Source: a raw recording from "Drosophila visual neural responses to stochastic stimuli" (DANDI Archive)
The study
The authors manipulate ion channel expression in single neuron types of the fly motion-detection circuit and ask how the timing of excitatory and inhibitory inputs relates to the speed tuning of motion detection. Mi1 is an excitatory medulla input to the direction-selective T4 cells.

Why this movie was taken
It is one of many recordings of neural activity in flies with different channel manipulations, collected to measure response dynamics. It was not chosen for what it shows and may be uneventful. A living female Drosophila melanogaster expressing a dominant-negative eag potassium channel in Mi1 is imaged in the optic lobe by two-photon microscopy (930 nm). There is one grayscale panel: GCaMP6f in Mi1, brighter when calcium rises. The session used visual stimuli, but what was shown in this clip, and when, is not stored. Stripes or uniform background flicker are probably stray stimulus light. The clip has 195 frames, each averaging 4 raw frames, about 0.31 s apart, 0 to 59.69 s, assuming 13 Hz (the series header says 3 Hz, taken as an error). The averaging hides faster changes. Frames appear already motion-corrected; 106 raw frames shifted by over 8 px were moved back, leaving black margins and possible jumps. Contrast is fixed, smoothing is 1 px, no bleaching correction was made, orientation may be rotated or mirrored, and the scale is unknown.

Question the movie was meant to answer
Does fluorescence in the Mi1 neurons change over the clip, and if so where, when and how, as distinct from movement or stray light?

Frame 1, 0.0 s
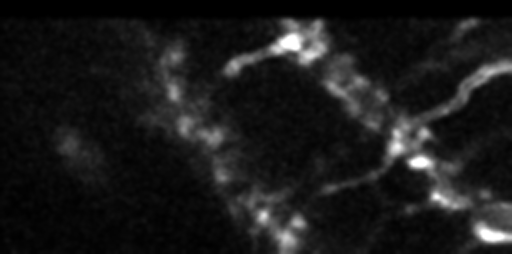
Mi1 is a cholinergic, columnar ON-pathway neuron of the fly medulla. From other work, L1 inhibits it through glutamate-gated chloride channels, with a GABAergic contribution, and a light increment relieves that inhibition [PMC6845231]. Mi1 then depolarizes, calcium enters through voltage-gated channels, and its deep terminals in layers M9/10 excite T4 dendrites [PMC5435463]. Each cell also arborizes in M1 and M5, one cell per visual column. Eag potassium channels help repolarize the membrane; the dominant-negative subunit should weaken that current and could prolong or enlarge Mi1's responses. The study asks how such changes in input timing affect T4 speed tuning.

Here the Mi1 arbors form two beaded bands. Thick fibres join one band from outside, as neurites from cell bodies in the medulla cortex would, so that band is likely M1. Thin neurites leave it toward the second band, probably M5, as single axons crossing between layers would. The faint patch beyond could be M9/10, mostly outside the focal plane. A bright-rimmed profile at the far end of M1 lies in line with the band, so it is probably a loop of arbor rather than a cell body.

GCaMP6f is already visible in the varicosities, with a few much brighter than their neighbours. They may hold more calcium, but denser membrane, higher expression or better focus would look the same. One frame therefore gives only a baseline; activity would appear as brightening and decay in arbors that stay in place.

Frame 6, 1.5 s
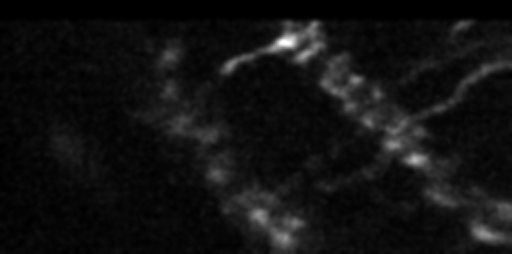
Mi1 calcium probably falls across many columns in this interval, slowly at first and then faster. The end of M1, its incoming fibre and upper M5 have already lost about a fifth to a third of their signal by 0.9 s, while the lower M1 varicosities and the axon heading from M1 toward M5 nearly hold theirs. Between 0.9 and 1.5 s, M1, the fibre, that axon, M5 and the faint deep patch all drop together, to about half to three quarters of where they began, as a shared loss of excitatory drive would produce. GCaMP6f decays fast enough to report this.

Focus adds unevenness. The thin axon loses definition as well as intensity, and a stretch of M1 between the brightest clusters resolves into more distinct beads. The brain drifts only slightly sideways meanwhile, and a small axial shift or tilt could go with it. The lower M5 arbors lose least, about a quarter. Because layers at different depths dim together, defocus alone is the weaker explanation, though one fall cannot exclude it. Nothing here yet reveals the effect of reduced Eag current.

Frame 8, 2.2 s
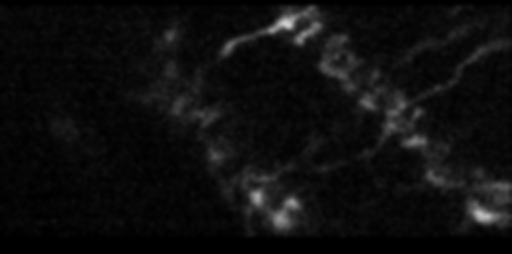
Mi1 calcium probably completes its fall here, reaching a low level shared by M1, M5 and the deep patch. M1 and upper M5 lose about another quarter or more between 1.5 and 2.2 s, and the deep patch loses a third. The lower M5 varicosities again lose least.

At 1.8 s the neurite leaving the end of M1 and the incoming fibre each appear twice, but this comes from averaging differently aligned frames; the brain itself has barely moved. By 2.2 s the neurites are single and sharp, so blur cannot account for a signal that remains low.

The plane does change a little. The axon that had lost definition at 1.5 s can be followed from M1 almost to the M5 varicosities, although it is dimmer. It lines up with the incoming fibre, as expected if one Mi1 cell sends its neurite through M1 toward M5. Better definition with lower brightness fits falling calcium in an axon that has come into focus. A contribution of tilt to the uneven loss in M1 cannot be excluded.

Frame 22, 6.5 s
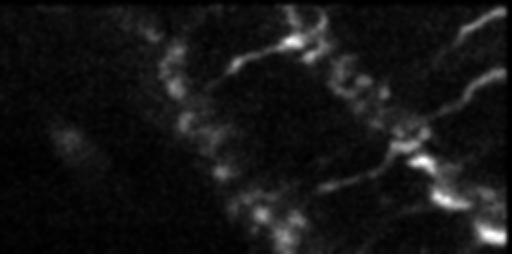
Mi1 calcium probably rises across many columns at the end of this interval. After the tissue shifts and blurs at 2.8 s, the arbors settle into a slightly different plane by 3.7 s and stay dim through 5.8 s, although their beads and axons are resolved. The rise begins at 6.2 s in the M1 varicosities farthest along the band, the axon toward M5 and the deep patch. By 6.5 s most structures are well above their earlier level, nearly in place: those far M1 varicosities have more than doubled, and M5 and the connecting neurites have also risen. Tissue far from the arbors barely brightens, which argues against added stray light; the gap between the layers gains slightly, probably from out-of-focus Mi1 signal.

A rise shared by all layers fits depolarization spreading through whole Mi1 cells, perhaps after a light increment releases them from L1 inhibition. The slower gain at the end of M1 could mean columns differ in drive, but a small focus change may exaggerate this. Without a stimulus record or control, the rise cannot be attributed to reduced Eag current.

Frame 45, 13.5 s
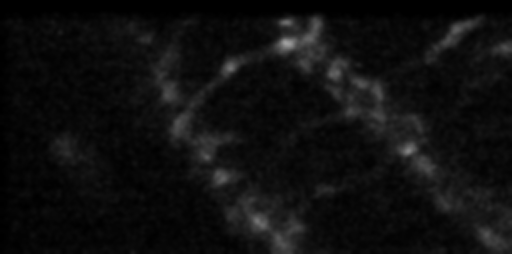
Mi1 calcium probably builds further, stays raised for several seconds and then falls across many columns. M1 and M5 keep gaining until about 8 s, so the response does not peak at onset and sag. The M1 varicosities farthest along the band dip at 6.8 s but are bright again by 8.0 s, while the axon at the band's other end brightens and can be followed to M5. From 10.5 s lower M1 and its axon begin to dim, and by 12.0 s both layers, the deep patch and the neurites have lost about a third to two thirds with their arrangement nearly unchanged, as expected if depolarization ends and calcium is cleared. By 13.5 s another faint neurite and altered incoming fibres show that the plane has also moved.

The faint stray light in empty tissue suggests a cause. It flickers while calcium is high, then from about 11 s settles into steady stripes of nearly the same average brightness. In wild-type Mi1, a 5 s light step gives a peak that decays to a plateau within 2 s [PMC6845231]. The climbing response here looks more like repeated light increments summing. Weakened Eag repolarization could add to it.

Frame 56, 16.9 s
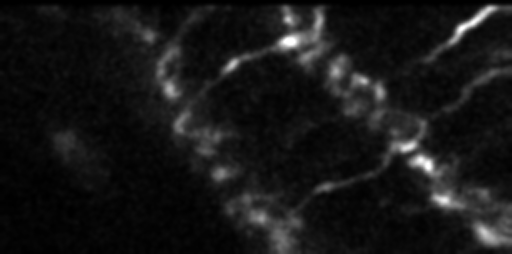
Mi1 calcium probably rises again across many columns at the end of this interval. The plane changes first: by 14.2 s the axon leaving M1 reappears, and by 14.8 s an incoming fibre, a loop of M1 arbor and that axon toward M5 line up, probably one Mi1 cell. The arbors then hold this arrangement and stay dim through 16.0 s. They brighten at 16.3 s, dip slightly at 16.6 s and are brighter still by 16.9 s. M1 varicosities, incoming fibres, axons and upper M5 gain most, while the lower M5 arbors and deep patch gain less and tissue far from the arbors stays dark. Depolarization of whole cells would explain the shared rise; its unevenness probably reflects focus or differing drive.

Signal has now fallen near 1.5 s, risen near 6.3 s, fallen near 11.5 s and risen near 16.5 s, suggesting a roughly 5 s alternation. The stray light changes with it: steady and striped from about 11 to 16 s, flickering again as calcium rises, with little change in its average. Mi1 is therefore probably responding to alternating flickering and steady light rather than to light and dark, and weakened Eag need not set the pace.

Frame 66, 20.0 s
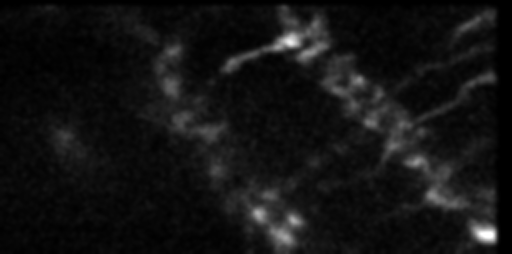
Mi1 calcium probably stays high until about 19.4 s, then may dip, but the brain drifts and confounds that dip. At 17.5 to 17.8 s the M1 and M5 arbors remain bright in nearly the same plane, and the deep patch, presumably M9/10, is now clearly brighter too. This strengthens the case that the rise spread through whole Mi1 cells.

From 18.5 s the M1 loop gives way to a beaded arbor while its incoming fibre sharpens, so the plane is sliding through the same column before any broad dimming. The brain then drifts steadily to one side through 20.0 s, when M1, upper M5 and the neurites are dimmer. One axon can still be seen near M1 and disappears before M5, another nearly vanishes, a further incoming fibre becomes clearer, and the lower M5 varicosities lose less. Calcium loss alone would not do this.

The signal is still well above the earlier low phases, and the stray light still flickers, so this is probably not the end of the driven phase.

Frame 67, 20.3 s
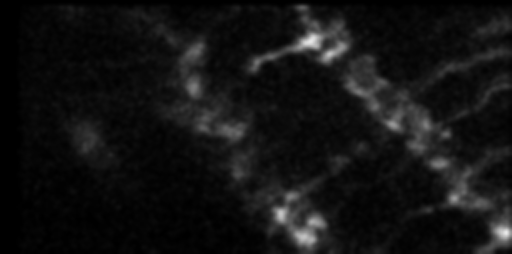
The focal plane keeps sliding through the tissue in this single 0.3 s step, and that explains the Mi1 changes better than calcium does. The apparent jump of M1, M5 and the deep patch is mostly a change in frame alignment; the brain itself continues the sideways drift already under way. Neighbouring neurites change in opposite directions. One incoming fibre strengthens while two others dim. The short neurite below the middle of M1 is lost, and a stretch of axon next to the lower M5 varicosities becomes clear. Depolarization could brighten or dim cells, but it would not swap which segments are visible this way.

The new plane catches a fibre entering the lower part of M1, its arbor, and an axon leaving toward M5, probably all one Mi1 cell. The lower M5 varicosities brighten slightly, while the deep patch dims slightly, so no shared calcium rise is evident. The stray light falls to about half in this frame; a brief dark moment in the stimulus might be holding Mi1 at its intermediate level.

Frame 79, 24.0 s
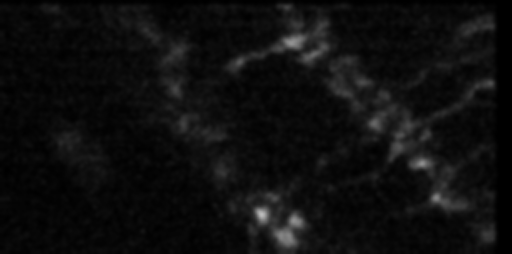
Mi1 calcium probably recovers briefly and then falls across many columns between 21.2 and 22.2 s. At 21.2 s M1, upper M5, the deep patch and an incoming fibre brighten together by roughly a fifth to a half, so the preceding dimness was not yet the end of the response. They then dim together with their arrangement largely preserved, and are lower still at 22.8 s, as expected if depolarization ends and calcium is cleared. The lower M5 varicosities again lose least, in the plane that shows them best.

The brain keeps almost the same position during the fall, which makes it easier to trust than the dimming at 20.0 s. At 23.4 and 23.7 s the arbors look smeared or doubled, largely because differently aligned frames were averaged while the brain drifted slightly back. Lower M1 brightens briefly, but the deep patch and most of M5 do not follow. By 24.0 s the arbors are single and still dim.

The fall comes about 5 s after the rise near 16.5 s, and steady striped stray light returns at about 21 s, just as it begins. A stimulus switching from flickering to steady light is the likeliest cause.

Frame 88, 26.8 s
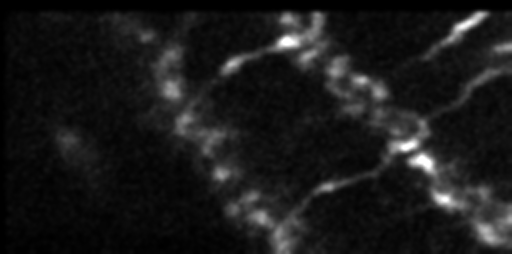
Mi1 calcium stays low until about 26.2 s and then probably rises about twofold across many columns by 26.8 s, but the brain moves at the same time. From 24.0 to 25.8 s the M1 and M5 arbors hold their arrangement and stay dim, apart from a brief flicker at 24.9 s. At 26.2 s the tissue has already shifted back, yet it is still dim, so movement alone does not brighten it. At 26.5 s neurites are doubled and smeared. By 26.8 s it is sharp again, and M1 varicosities, upper M5, incoming fibres and axons are all much brighter, with one axon traceable from M1 to M5. The deep patch has nearly doubled too, as depolarization of whole cells predicts.

Better focus explains part of this, since new fibres appear and the brightest beads of the lower M5 cluster are lost even though that region as a whole brightens.

The rise comes about 5 s after the fall near 21.5 s and follows the loss of the steady stripes from the stray light. The stimulus might both drive Mi1 and make the fly move, but that is a guess.

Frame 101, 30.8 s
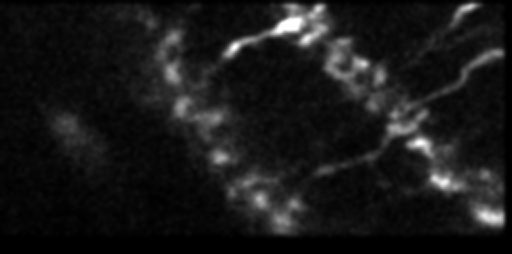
Mi1 calcium probably stays raised across many columns for these 4 s, with no clear shared fall and only modest dips. From 26.8 to 29.5 s, the M1 and M5 arbors, fibres and axons stay bright in nearly one plane. The deep patch, presumably M9/10, becomes a little clearer, and faint neurites below M1 come and go, as small focus shifts would cause.

By 30.2 s the plane has changed: the M1 loop gives way to a branched, beaded arbor joined to a sharper incoming fibre, much as at 18.5 s. The two forms are probably different depths of the same column's arbor. That column's axon toward M5 dims with the change, then by 30.8 s the axon, fibre, M1 and deep patch brighten in a similar arrangement. A small calcium rise is possible, but settling focus could do the same. The double neurites at 30.5 s come from averaging differently aligned frames.

The stray light goes on flickering throughout, so repeated light increments could sustain this plateau. Weakened Eag repolarization could help by slowing the decline between them. If the roughly 5 s alternation is real, a fall should follow soon.

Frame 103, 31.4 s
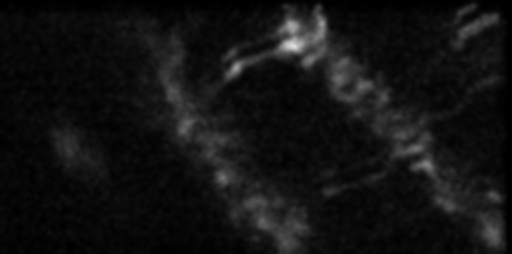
Mi1 calcium probably falls across many columns in this interval. By 31.1 s, lower M1, M5, one incoming fibre and the deep patch are already dimmer by a tenth to a third while neurites remain single and sharp. By 31.4 s lower M1 and the incoming fibre have lost roughly half of their 30.8 s signal, and upper M5 more than a third. The end of M1 and its axon lose less and later. Loss of excitatory drive followed by calcium clearance would produce this shared decline, and the small lag might mean that columns lose drive in sequence.

At 31.4 s the axon leaving the end of M1, an incoming fibre and the axon heading toward M5 each appear as two parallel copies. This comes from averaging differently aligned frames and exaggerates any real movement. It spreads each thin neurite's signal, but the average over whole arbors should fall much less than it has. The deep patch takes its loss before 31.1 s and then holds.

The stray light becomes steady and striped again at about 31 s, as it did before the falls near 11.5 and 21.5 s. The timing fits the proposed 5 s alternation.

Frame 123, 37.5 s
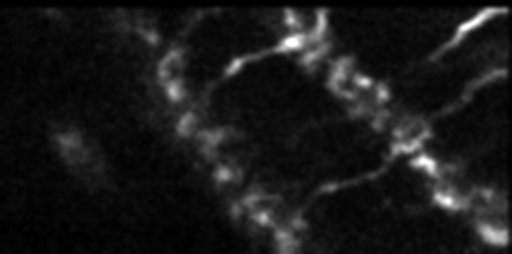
Mi1 calcium stays low across many columns until about 35.7 s, then probably rises in two steps by 37.5 s. Neurites are single at 31.7 to 32.0 s, doubled at 32.3 s by mixed alignment and sharp by 33.5 s, yet M1, the fibres and the deep patch remain dim in nearly all these frames, so smearing cannot explain the loss. A small plane change around 34.5 s makes one M1-to-M5 axon more continuous while lower M1 dims further.

Lower M1 begins to gain at 36.0 s. By 36.6 s lower M1 has about doubled, and the axon toward M5, upper M5 and the end of M1 have risen too, nearly in place. All dip at 36.9 to 37.2 s, then brighten again at 37.5 s along with the deep patch, while tissue far from the arbors stays dark. Focus may exaggerate lower M1, but whole-cell depolarization fits best.

Rises near 6.3, 16.5, 26.5 and now 36.4 s suggest a cycle of roughly 10 s, about half high and half low. The stray light is steady while calcium is low and flickers while it is high. A repeating stimulus therefore probably sets plateau length, although weakened Eag repolarization could still alter its size or decay.

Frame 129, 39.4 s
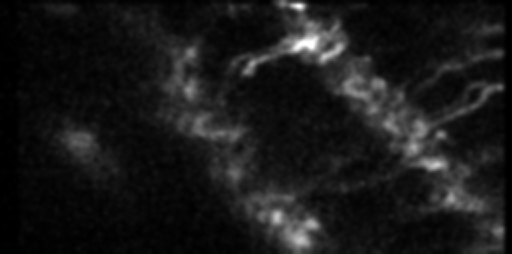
Mi1 calcium probably stays raised across the columns through this interval, while slow brain drift causes most of the changes. M1, M5 and the fibres dip together at 37.8 s but recover by 38.2 to 38.5 s, so this is flicker rather than the end of the response.

The brain then drifts steadily to one side and the focal plane slides. By 39.1 s the lower M1-to-M5 axon fades while another incoming fibre and a faint neurite below M1 appear, and the lower M5 cluster brightens. At 39.4 s the tip of the upper axon and part of one incoming fibre appear double. Averaging of differently aligned frames accounts for this, with only a small further drift of the brain. Some of the brightest lower M1 varicosities weaken. The deep patch, presumably M9/10, does not dim and lower M5 stays bright, which argues against a shared calcium fall.

The lower M5 cluster thus regains prominence during the same sideways drift that revealed it near 20 s, supporting focus over resting signal. If the 10 s cycle holds, a sustained fall should come near 41 to 42 s.

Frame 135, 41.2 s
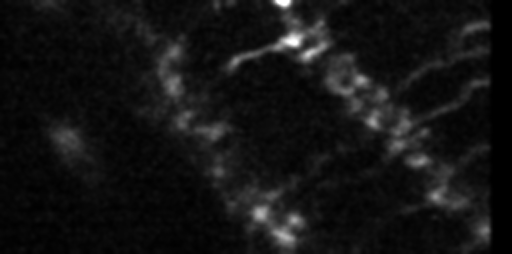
Mi1 calcium probably begins to fall at the end of this interval. By 40.0 to 40.3 s the doubled neurites have become single, and lower M1 varicosities, two incoming fibres and a stretch of axon toward M5 are bright and crisp. The plateau therefore outlasted 39.4 s.

At 40.6 s, lower M1 loses a third or more of its signal, and upper M5, the fibres, the deep patch and the end of M1 lose a sixth to a third, with their arrangement nearly unchanged. At 40.9 s neurites appear double only because differently aligned frames were averaged; the brain stays close to where it was. By 41.2 s the neurites are single again and these structures remain dim, so the loss is probably calcium clearance as depolarization ends. The axon at the end of M1 and the lower M5 cluster stay fairly bright, so columns may differ in timing, or focus may add unevenness.

The fall starts about 4 s after the 36.4 s rise, slightly earlier than predicted, and the stray light is settling into steady stripes by 41 s. It supports the roughly 10 s cycle if it persists.

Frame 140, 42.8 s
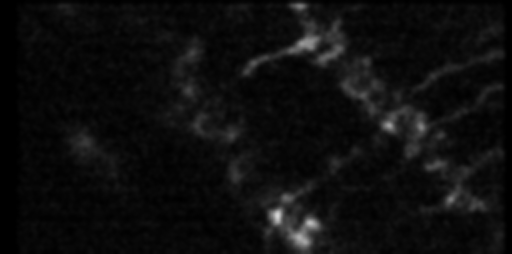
Mi1 calcium probably continues to fall across many columns. After a slight recovery of some arbors at 41.5 s, the middle and end of M1, the axon at its end, upper M5 and the deep patch dim stepwise to 42.2 s while keeping nearly the same arrangement, as expected if depolarization ends and calcium is pumped out. At 42.5 s the axon and incoming fibres double, again from averaging differently aligned frames rather than a large brain movement. By 42.8 s they are single again, and these structures are dimmer still.

Not every arbor follows. The lower M5 cluster stays bright and an axon reaching it becomes more continuous, so the plane probably favours that column. The end of M1 passes half of its fall about 0.7 s after lower M1. It also lagged in the falls near 11.5 and 31.5 s, which makes a chance focus change less likely and suggests that columns lose drive at slightly different times.

The persisting fall, in the predicted 41 to 42 s window and under steady stray light, strengthens the roughly 10 s cycle. A stimulus remains the likelier pacemaker than weakened Eag current.

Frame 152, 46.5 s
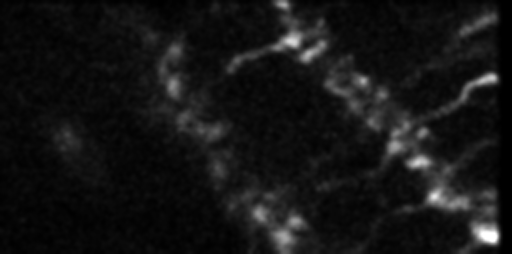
Mi1 calcium probably stays low until about 45.8 s, then rises across many columns by 46.5 s. The lowest M1 varicosities brighten first, at 44.9 s, and most arbors flicker up slightly at 45.2 s before sinking back. By 46.5 s most of M1, the axon at its end, upper M5 and one incoming fibre are clearly brighter, lower M1 having gained by about half or more, while tissue far from the arbors stays dark. The deep patch gains more modestly. Whole-cell depolarization would explain this shared gain, and lower M1 again leads the end of M1.

Focus also contributes. Two axons leaving lower M1 become traceable toward M5 as part of an M1 loop fades, and the brightest lower M5 beads soften although that region holds its signal overall. A very bright profile beyond lower M1, probably a loop of arbor, appears at 44.6 s, weakens at 45.2 s and returns. Since its neighbours do not follow, it is probably crossing the focal plane.

This rise falls about 10 s after the one at 36.4 s, as the stray light's steady stripes give way, strengthening the case for a repeating stimulus over an effect of reduced Eag current.

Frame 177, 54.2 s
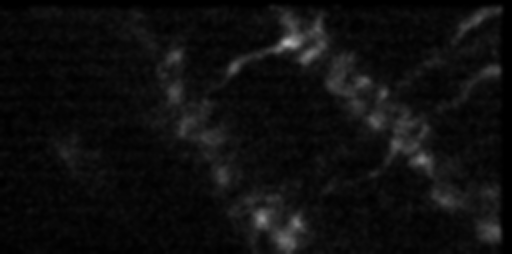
Mi1 calcium probably stays raised across many columns until about 51.1 s, then falls and remains low through 54.2 s. The brain shifts and smears at 47.7 s, but by 48.6 s the M1 arbors, incoming fibres and axons are sharp and bright again, and the deep patch, presumably M9/10, has gained as well. A smaller step down comes at 50.5 s. The main fall runs from 51.1 to 51.7 s, when M1, upper M5, the fibres and the deep patch dim with much the same arrangement, lower M1 losing about half. They dim further by 52.9 s. Calcium clearance after depolarization ends fits best: at 54.2 s lower M1 and its axon look much as they did at 48.9 s, only fainter. The lower M5 cluster again loses least, and local fibre changes still suggest small focus shifts.

The bright profile beyond lower M1 also falls, but with a brief return at 52.0 s that its neighbours do not share. It is probably responsive Mi1 arbor that also moves in and out of focus.

This fall comes about 10 s after the one near 41.4 s, shortly after the stray light turns steady again, so a repeating stimulus remains the likeliest pacemaker.

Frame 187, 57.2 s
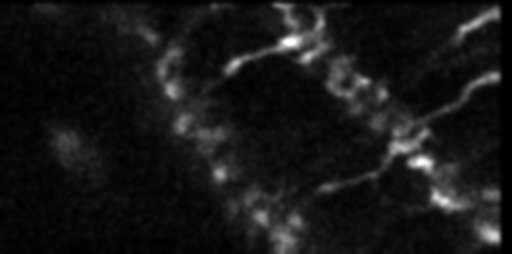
Mi1 calcium probably stays low until about 56.0 s, then rises rapidly across many columns. A small plane change comes first: an arching neurite near upper M5 appears by 55.1 s while most arbors remain dim. Lower M1 varicosities begin to gain at 56.3 s, then M1, its end axon, upper M5 and an incoming fibre brighten sharply by 56.6 s, most of them by half or more in one step. By 57.2 s the deep patch, presumably M9/10, gains too, while tissue far from the arbors stays dark. Whole-cell depolarization fits this shared rise. The deep patch's later gain could reflect slower local calcium build-up, but focus could also delay it.

One incoming fibre now runs into lower M1, in line with an axon toward M5, probably a single Mi1 cell. Even the lower M5 cluster gains by more than half, which supports a rise in calcium over a change of plane. The arching neurite fades, so focus still contributes. The profile beyond lower M1 nearly vanishes at 55.7 s and returns before most neighbours, probably because it crosses the focal plane as well as responding.

This rise, again about 10 s after the last and just as the stray light starts to flicker, further favours a repeating stimulus, but does not isolate any effect of Eag.

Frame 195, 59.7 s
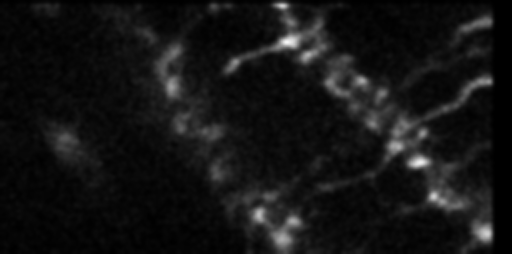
Mi1 calcium probably stays raised across many columns to the end of the clip, easing slightly but with no sustained shared fall. M1, both M1-to-M5 axons and the brighter incoming fibres remain prominent, and the deep patch, presumably M9/10, brightens by 58.8 s before easing slightly.

The brain drifts slowly to one side and the focal plane shifts by 58.2 s. The stub of a fibre near lower M1 fades while fainter incoming fibres and a thin neurite from lower M1 come into view. The lower axon becomes thinner and dimmer as the lower M5 varicosities brighten. Such opposite changes fit a tilt better than columns differing in activity, and they make the deep patch's small gain uncertain too.

A fall near 61 s, predicted by the roughly 10 s cycle, lies beyond this recording. Over the minute, Mi1 probably alternated between high and low calcium about every 5 s, roughly twofold apart. It was high while the stray light flickered and low while that light was steady, so a repeating stimulus is the likely driver, with slow brain drift superimposed. Without the exact stimulus or control flies, any effect of reduced Eag current on response size or decay remains unresolved.

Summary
Mi1 neurons carry light-increment signals from outer to deep medulla, where from other work they excite T4. When an Mi1 cell depolarizes, calcium enters and its GCaMP6f brightens. Here beaded arbors, probably M1 and M5, are joined by thin axons, with a faint patch presumed to be M9/10. Across these layers Mi1 calcium probably alternated, about twofold, between low and high roughly every 5 s, a cycle of about 9.9 s. It rose near 6.3, 16.5, 26.5, 36.4, 46.5 and 56.5 s, and fell near 1.5, 11.5, 21.5, 31.5, 41.4 and 51.4 s; the last high phase continued to 59.7 s. Faint stray light flickered while Mi1 was high and became steady and striped just before each of the last five falls, with little change in its average. The stimulus therefore probably alternated between fluctuating and steady light rather than light and dark. Other flies of this dataset, including one with a different Mi1 manipulation, show the same roughly 10 s alternation in stray light, so the rhythm belongs to the stimulus and not to weakened Eag current. All times depend on the assumed 13 Hz frame rate.

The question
Yes. Mi1 fluorescence changes most clearly in M1, upper M5, their axons and incoming fibres, and less strongly in the deep patch. The best evidence is that arbors keeping nearly the same arrangement brighten or dim together, about twofold, six times each way, while sideways brain position explains little of the change. The clearest cases are the falls at 21.2 to 22.2 s and 51.1 to 51.7 s and the rise at 56.0 to 56.6 s. Tissue far from the arbors barely changed with the cycle, so added stray light is not the cause; the gap between layers rose slightly, probably from out-of-focus Mi1. Most doubled neurites, as at 1.8, 31.4, 40.9 and 42.5 s, and the large jumps, as at 20.3 s, come from changes in frame alignment. True movement was mainly slow drift, with faster shifts near 2.8, 26.2 to 26.8 and 47.7 s. Drift did change the focal plane, and the lower M5 cluster often followed it. Exact amplitudes and decay rates cannot be trusted without a calcium-independent marker.

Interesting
Lower M1 tended to change before the end of M1, by up to about 0.7 s, in falls as well as rises. A change of stimulus reaching neighbouring columns in sequence could do this, as could columns with different sensitivity; tilt is less likely to repeat in both directions. Confidence is moderate that the order is real and low on its cause. Mapping receptive fields with known stimulus times, beside a static red marker, would test it.

Calcium stayed high, or kept climbing, for about 4 to 5 s per cycle. In wild-type Mi1 a 5 s light step gives a peak that decays to a plateau within 2 s [PMC6845231], and in another fly with the same Eag manipulation Mi1 fluorescence roughly halved within about 1.2 s of its peak while the stray light stayed on. Steady light is therefore a poor explanation for the plateaus, and summed responses to repeated increments a better one. Whether weakened Eag repolarization enlarges that summation is open. The same fluctuating stimulus in mutant and control Mi1, ideally with voltage imaging, would test it.

A real brain shift came with the rise at 26.5 s, but several other transitions occurred with little movement and the shift at 47.7 s came about 1 s after a rise. The stimulus might sometimes startle the fly. Confidence is low. Filming behaviour and aligning movement to stimulus onset, with darkness trials, would test it.

